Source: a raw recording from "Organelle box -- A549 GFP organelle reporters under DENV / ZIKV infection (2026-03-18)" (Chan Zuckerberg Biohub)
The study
Live human lung adenocarcinoma A549 cells, each well carrying one GFP-tagged organelle marker, were imaged in 3D on a spinning-disk confocal in four conditions: two uninfected wells, one well with Dengue virus and one with Zika virus. The collection allows organelles to be compared across these conditions over time.

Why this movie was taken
It is one of 16 uninfected control fields for this marker (wells A2 and B2); this one is from well B2. Left panel, grey: GFP-tagged TOMM70, a mitochondrial outer membrane marker, as a maximum projection that may not span the whole cell depth. Right panel, grey: label-free phase of the same field, one plane, reconstructed from brightfield. There are only 4 frames, at 0, 6, 12 and 18 h after the first frame, so cells can move, divide or detach unseen between frames. Scale 0.353 µm per pixel. Fluorescence is shown at fixed contrast with gamma 0.7, and the brightest parts can saturate; bleaching, drift and focus are not corrected. Fields of one well may overlap and are not independent replicates. The field was not chosen for what it shows.

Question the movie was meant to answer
Without virus, what do the mitochondrial signal and the cells look like over 18 h, as a baseline for the infected wells?

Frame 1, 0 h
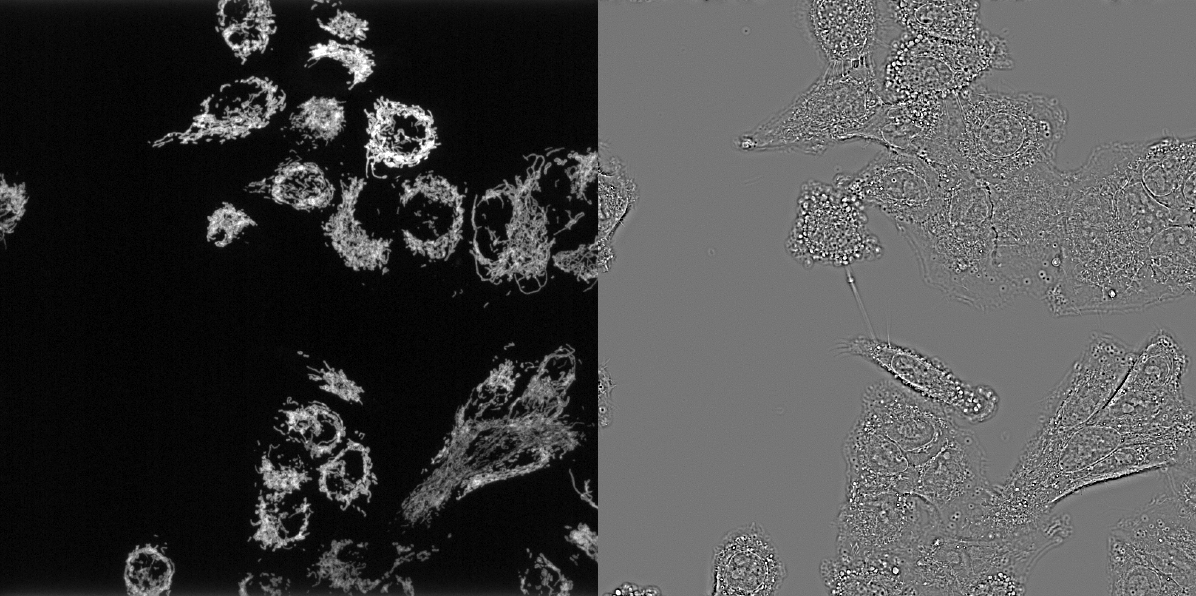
These A549 lung adenocarcinoma cells are spread in epithelial islands, and each keeps a dense mitochondrial network around its nucleus. TOMM70 is a receptor in the outer membrane that accepts chaperone-delivered precursor proteins for import, so its GFP tag outlines the organelle but does not report membrane potential or respiration. In mammalian cells generally, motors carry mitochondria along microtubules while fusion and fission set their length. Other studies link TOMM70 to antiviral MAVS signalling (PMC12667937) and show that flaviviruses can remodel mitochondria (PMC4696832, PMC7785723); this well supplies the uninfected baseline.

At the start the networks look intact: most cells hold short to medium tubules in rings or crescents around a dark nucleus, while their thin, spread margins in phase contain few mitochondria. Organization already varies without virus. In the elongated cells of the lower island, long filaments run along the cell axis, probably following microtubules, and a large cell in the upper island has long looping tubules. TOMM70 brightness also differs between neighbours, perhaps through expression or cell thickness.

One compact cell is studded with round bodies that bulge past its outline, so they are probably membrane blebs, though some could be vesicles. Blebs occur in cells that are spreading, dividing or dying (PMC6391022), and here they mark a poorly spread cell. A thin thread joins it toward a spindle-shaped neighbour whose blunt end carries similar bodies; the thread could be a retraction fibre, a membrane nanotube or a leftover division bridge. The compact cell's mitochondria are not dispersed into fragments.

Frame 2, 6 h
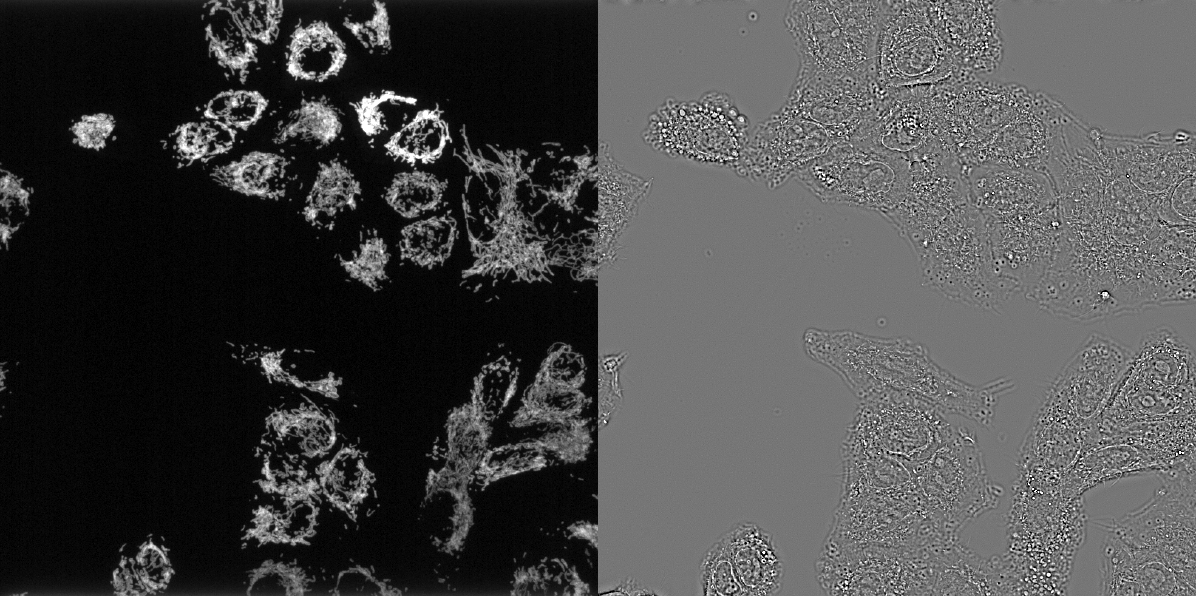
These uninfected cells are dividing and moving, and their mitochondria appear to be shared out between daughters and re-form networks. The brightest TOMM70 cell of the upper island is now replaced by two equally bright neighbours, probably sisters of a division missed between frames. Each holds roughly half its signal, which favours expression over thickness as the source of its brightness. Where the tapered cell, one ring-shaped cell and the crescent beside it lay, there are now three more pairs, and each pair's combined signal is within about 10% of the old network's. Up to four neighbours may therefore have divided within 6 h, though migration could also bring cells together. In mammalian mitosis generally, mitochondria fragment for inheritance (PMC8595210) and later fuse again; here the likely daughters already have perinuclear tubules.

The compact, bleb-covered cell has left its place and the thread is gone. A similar cell with nearly the same TOMM70 signal now touches the island's outer edge; if it is the same one, it crawled about 60 µm. The spindle-shaped neighbour has lost its blebs and flattened onto the lower island, with a mitochondrial strand linking two clusters, so blebbing in this well can give way to spreading. The large upper cell keeps long filaments, so network form still differs between cells without virus.

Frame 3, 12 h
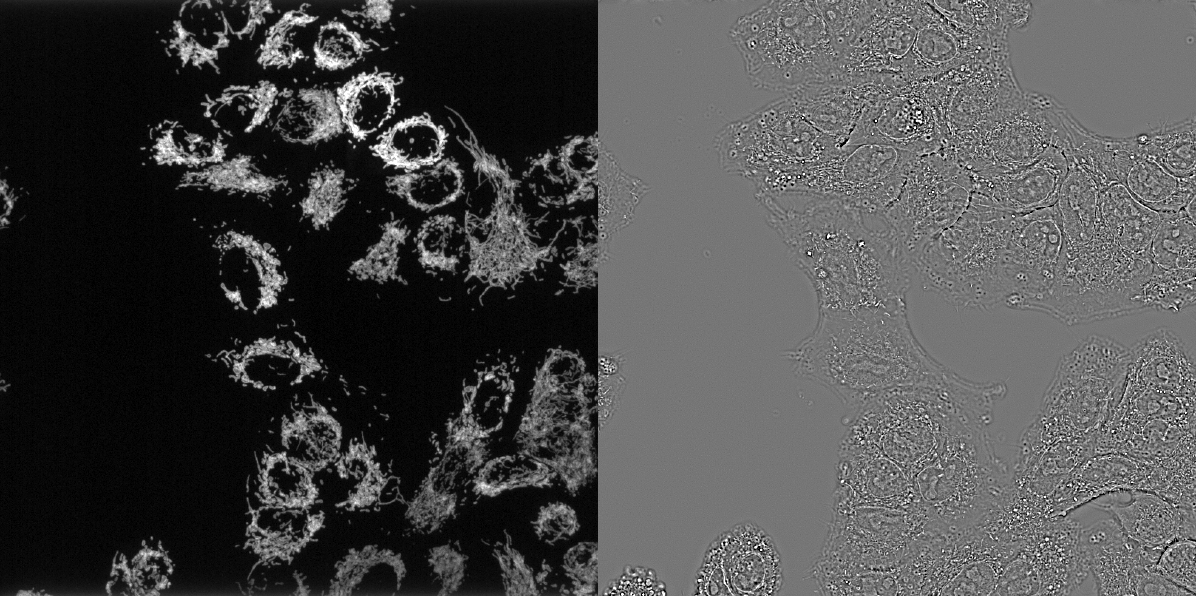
The uninfected cells are closing the space between islands by spreading and migrating, and they cover about 5 percentage points more of the field than 6 h earlier. A flat cell now bridges the upper and lower islands, its TOMM70-labelled mitochondria in a crescent to one side of the nucleus. The compact, bleb-covered cell is no longer recognisable at the upper island's edge. It may be this bridging cell, which would mean travelling some 75 µm and losing its blebs, or it may have flattened into the island's outer edge about 35 µm away while an edge cell moved into the gap. The bridging cell holds only a few bright granules, so they do not identify it, and a 6 h gap cannot exclude detachment.

The former spindle-shaped cell has broadened, and its two linked mitochondrial clusters are now a ring around the nucleus, probably because the network follows microtubules as cell shape changes. The two brightest cells stay similarly bright and both now have full perinuclear rings, which fits sisters respreading after division. Beyond them, toward the island's far edge, two cells pressed along a sharp border stand where one ring-shaped cell was, through division or migration. In the large cell with long filaments, phase now shows two nuclei that seem to share one network and one border, so it is probably binucleate. Networks remain tubular without general fragmentation, so redistribution and crowding belong to the virus-free baseline.

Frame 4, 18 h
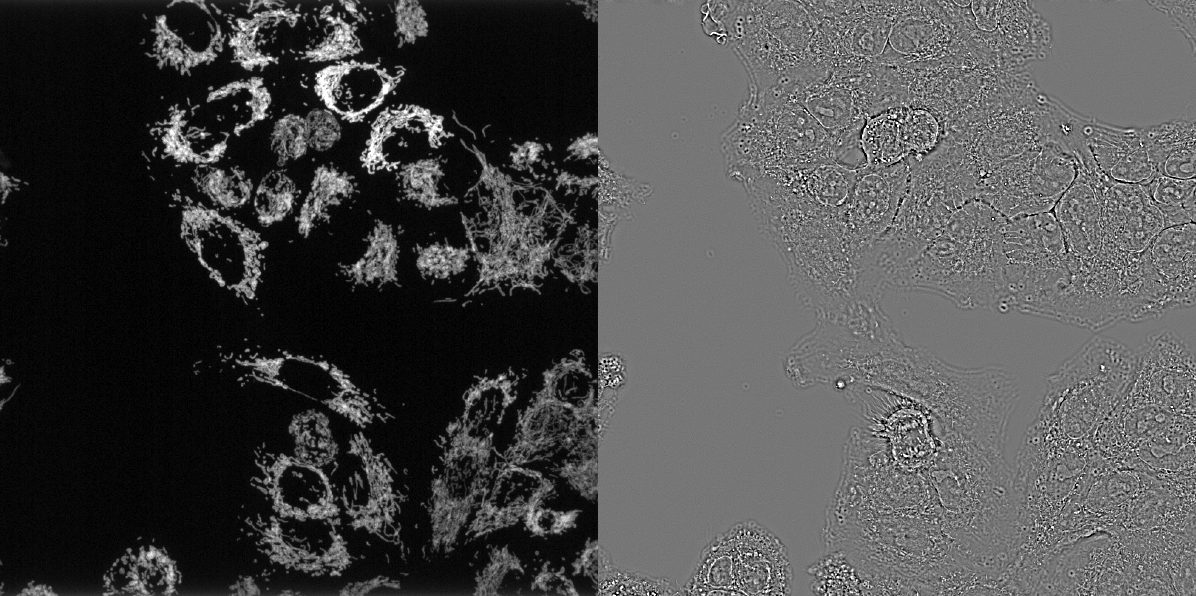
Cell division continues in this uninfected well. In the upper island, the dim cell beside the bright sisters has been replaced by two small, touching, rounded cells that each hold a little under half of its TOMM70 signal, very probably newly separated daughters not yet respread; both already contain mitochondrial filaments. Two similar networks where one elongated network lay nearby also each hold just under half of the old signal, which suggests a second division, though migration is possible.

In the lower island, one cell has rounded up, with spiky retraction fibres and a compact, dimmer network, part of which may now lie outside the projected depth. It may be entering mitosis or losing adhesion; no chromosome marker separates these.

The islands stay joined and the cells cover still more of the field. The bridge is only slightly narrower, roughly 25 rather than 30 µm at its waist, as the crescent-bearing cell has shifted about 13 µm toward the upper island, its mitochondria now almost encircling the nucleus. Its lower neighbour is stretched, with mitochondria drawn out along the cell. One bright sister's ring has opened into an arc, while the large, probably binucleate cell keeps long filaments. Without virus, then, rounding, division and reshaping alter networks without general fragmentation, so a single rounded cell in an infected well is not by itself evidence of viral damage.

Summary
A549 cells keep a tubular mitochondrial network around the nucleus and reshape it as they spread, migrate and divide. TOMM70, an import receptor of the outer membrane, shows where that network lies but not how well it respires. At 0 h most cells held perinuclear rings or crescents, while a few large or elongated cells carried long filaments. By 6 h two equally bright neighbours stood in place of the brightest upper-island cell, and three nearby networks had also become pairs with about the same combined signal, so up to four cells had probably divided; a compact, bleb-covered cell had left its place, and a spindle-shaped one had lost its blebs and flattened. By 12 h spreading cells had bridged the two islands, and the former spindle-shaped cell's two mitochondrial clusters had become a ring, probably along rearranging microtubules. By 18 h the bridge persisted, slightly narrower, two small, touching cells had replaced a dim one, very probably by division, and a lower-island cell had rounded up. Networks rearranged with cell shape throughout, without general fragmentation. The divisions themselves fell between frames and are inferred.

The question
Partly answered. All four frames show that uninfected cells keep mainly tubular, perinuclear mitochondria while cells come to cover about 12 to 13 percentage points more of the field. Shape and TOMM70 brightness vary between cells from 0 h onward. The 6 h and 18 h frames support division, 12 h shows spreading and bridging, 0 and 6 h show blebbing, and 18 h shows that rounding and a compact network can occur without virus. These are therefore weak signs of infection when seen in single cells. The movie cannot give division or death rates, fission and fusion dynamics, or mitochondrial function, and one field cannot show well-to-well variation. Modest brightness trends are uncertain because bleaching and focus are uncorrected, bright networks may saturate and the projection may miss part of the cell.

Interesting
1. The probable sisters of the brightest cell start with roughly half its signal each, and by 18 h each has about 85% of it; the dim pair at 18 h splits its dim predecessor's signal. TOMM70-GFP may be partitioned at division and then made again to a heritable level. Moderately sure of the sharing, less of the regrowth, since saturation at 6 h and respreading could exaggerate it. Test: track lineages every 10 minutes and compare unsaturated 3D GFP with TOMM70 antibody and mitochondrial mass.

2. The large upper-island cell keeps long filaments in every frame with no evident division, while neighbours appear to divide, and at 12 and 18 h two nuclei seem to lie within its border. It is probably binucleate, and may be polyploid or arrested with elongated mitochondria, or merely flat enough to reveal long tubules. Sure of the filaments' persistence, fairly sure of two nuclei, unsure of the cause. Test: membrane and DNA stains, EdU, senescence markers and 3D network measurement.

3. Heavy blebbing can be reversible rather than a step toward death: the spindle-shaped cell lost its blebs and spread by 6 h. The compact, bleb-covered cell may have done the same by 12 h, in the bridge or in the island's edge, but its identity is uncertain across gaps. Moderately sure for the spindle cell, low confidence for the compact one. Test: frequent imaging with membrane, cortical actin and caspase reporters.

